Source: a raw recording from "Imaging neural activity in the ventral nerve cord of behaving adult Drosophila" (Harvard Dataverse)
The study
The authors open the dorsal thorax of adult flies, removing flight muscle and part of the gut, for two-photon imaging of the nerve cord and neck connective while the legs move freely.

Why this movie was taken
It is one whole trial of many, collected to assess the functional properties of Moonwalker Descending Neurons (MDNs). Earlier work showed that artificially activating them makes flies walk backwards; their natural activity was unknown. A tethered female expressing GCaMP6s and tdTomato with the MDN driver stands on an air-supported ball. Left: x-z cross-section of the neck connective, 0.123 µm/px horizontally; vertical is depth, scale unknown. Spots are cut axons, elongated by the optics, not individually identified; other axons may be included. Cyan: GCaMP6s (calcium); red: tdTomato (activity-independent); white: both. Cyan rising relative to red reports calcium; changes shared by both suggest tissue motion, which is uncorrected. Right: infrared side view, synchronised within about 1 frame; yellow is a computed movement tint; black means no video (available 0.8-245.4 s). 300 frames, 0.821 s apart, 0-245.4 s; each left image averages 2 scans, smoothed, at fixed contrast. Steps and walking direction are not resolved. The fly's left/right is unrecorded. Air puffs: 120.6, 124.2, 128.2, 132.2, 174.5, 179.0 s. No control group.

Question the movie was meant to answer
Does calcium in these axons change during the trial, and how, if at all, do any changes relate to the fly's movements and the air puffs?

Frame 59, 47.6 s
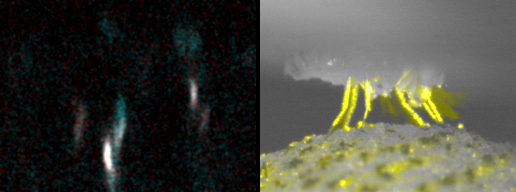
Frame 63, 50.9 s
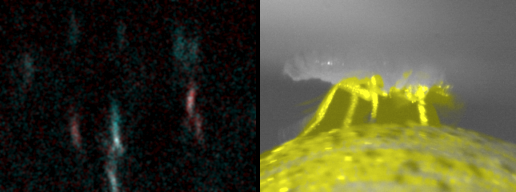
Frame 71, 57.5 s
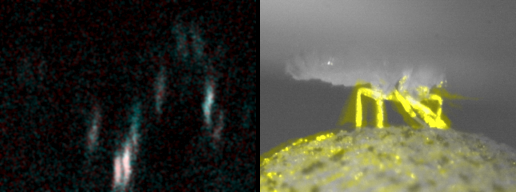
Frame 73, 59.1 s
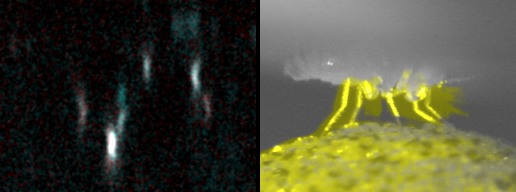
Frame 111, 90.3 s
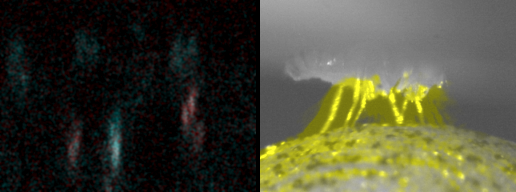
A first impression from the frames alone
One axon repeatedly has calcium bouts with little participation from its neighbours. Seen: around 47, 57, 153-159 and 188 s the upper profile turns white or GCaMP6s-rich while its neighbour and the opposite profile stay mostly tdTomato-dominated. Those two can also become strongly GCaMP6s-rich (245.4 s), so poor expression alone does not explain their silence. Established: the notes cite MDNs as gap-junction coupled and synchronous. Inference: either coupling is weak enough to allow independent firing, small events fall below detection in the other axons, or this profile is not an MDN.

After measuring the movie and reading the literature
One backward-walking axon responds more in small bouts
In one of two flies, one of three nerve fibres thought to belong to the backward-walking command cells brightened more than its two partners in all 16 small calcium bouts counted over two trials, while the partners, weak in these bouts but not silent, caught up during large events.

Moonwalker Descending Neurons (MDNs) are four cells that can make a fly walk backwards. A recent preprint argues that gap junctions make them fire together. The first reader saw one axon profile light up repeatedly while its neighbour and the opposite profile stayed dark.

What could not be settled comes first. The profiles are unidentified, spikes were not recorded, and the effect appears in one fly of two. A single shared curve predicts the partners poorly in this movie once clipped frames are left out and the fit is cross-validated (R2 0.45 and 0.32).

The imbalance itself is seen. By one event rule, the upper axon exceeds both partners in 11 of 11 small events here and 5 of 5 in the same fly's other trial, more than twofold in 10 and 2 of them. In the second fly it does so in 1 of 23. The rule mostly triggers on the upper axon, which inflates the first counts. In absolute ratio units the partners reach a quarter to a third of its change, for every ROI placement. The added green lies on the axon's own red profile, and the relation is the same whether or not a drifting neighbour is in view.

But the partners are not silent. The opposite profile, too far for spill, rises in 9 of 10 hand-set bouts. In large events all three reach similar absolute changes, though the upper axon still leads relative to its own baseline.

Could processing have produced it? Averaging two scans and smoothing may spill light into the close neighbour, which would hide an imbalance, and cannot reach the opposite side. Clipping flattens the upper axon in large events only. An unknown black level would rescale each ratio but not the difference between small and large events. The raw data were not opened.

The simplest account is mostly shared drive seen through unequal response curves, plus some private activity. For sharing: zero lag, a convex relation, and good cross-validation in the other trial (0.97, 0.94; 0.83 and 0.88 without clipped frames). For a private part: two neighbouring bouts with equal upper-axon ratios gave opposite-side signals of 1.02 and 0.82, and the first bout left the opposite side flat. Indicator set-point and true excitability remain untested.

The nearest paper is the source itself: left-right MDN correlation 0.93, cells treated collectively. Its supplementary scatter, which I could not see, may show the bend. What is left as new is unequal participation by event size in one fly. Unequal calcium responses among cells of one type are ordinary (general knowledge). Single-cell labelling with voltage recording would settle it.

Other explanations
1. Private firing of one MDN through weak coupling. For: matched-U bouts with different O; flat O at 47 s; weak cross-validated prediction in this movie. Against: O rises in 9 of 10 hand-set bouts, zero lag, and a single curve generalises in 1320. The correlation of O and L residuals given U (0.19) does not discriminate: fly 3, without imbalance, gives 0.17-0.33. About 0.28.

2. U is not an MDN or overlaps another axon. For: unidentified; its quiet ratio is lower (0.37 versus 0.56, 0.64). Against: it joins every large event in both fly-1 movies; its added green shows no shift or broadening. Exact overlap is not excluded. About 0.1.

3. Tissue motion or plane shift. For: U correlates weakly with a profile drifting into view (rho 0.39) and with vertical shift (-0.41). Against: steady red, same slopes with that profile absent or present. Under 0.02.

4. Display clipping. It exaggerates U's plateau, strongly in 1320 (G 2827, R 3887 pixels; here G 660, R 0), but cannot make the small-bout imbalance.

5. Poor expression in L and O. Against: they match or pass U in absolute ratio change in large events.

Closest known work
Nearest: PMC6197219 (opened), the same recordings. Same: high overall correlation (r = 0.93 left-right; here U-O 0.86, L-O 0.92). Left as new: unequal participation by event size, and within one side, in one fly.

PMC13001486 (opened, 2026 preprint): four MDNs coupled by Inx8 gap junctions; stimulating one often drives its neighbour synchronously, shown with a voltage indicator and optogenetics. It quotes Sen et al. as theorising that MDNs can act independently, and disputes it. Differs: evoked, not natural activity of axons in behaving flies. It names resting-potential differences and gap-junction regulation of response magnitude as factors.

PMC7710706 (keyword passages opened): MDN targets and optogenetic activation; nothing on unequal MDN activity there.

PMC9605690 (keyword passages opened): descending-neuron population imaging; cites Sen 2017 for turning through asymmetric MDNs; no per-MDN traces there.

PMC8060029 (keyword passages opened): GCaMP6 amplitude versus spikes in mouse neurons, with substantial trial-to-trial variability. Supports only that fluorescence size is not spike count.

PMC13183324 (search result only): calcium imaging did not reveal known electrical coupling in tadpole neurons. Sen 2017 was not found by search.

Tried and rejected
Registering the left profile alone over the full range jumped to another axon; replaced by bounded local tracking. Neighbour contamination and plane shift: rejected. Poor expression and ROI choice: rejected. Two differently behaving axons stacked in O: its thirds gave similar bouts, so no support. The residual-correlation test did not discriminate. A single curve for the whole of this movie: weakened by cross-validation. Ball movement tint: weak relation to U (rho -0.18 before 192 s); walking direction cannot be read from it. Puffs in 1320: U did not clearly stand out (changes U/L/O 0.06/0.05/0.07, 0.44/0.32/0.15, -0.16/-0.21/-0.02); overlapping windows, not a formal test.

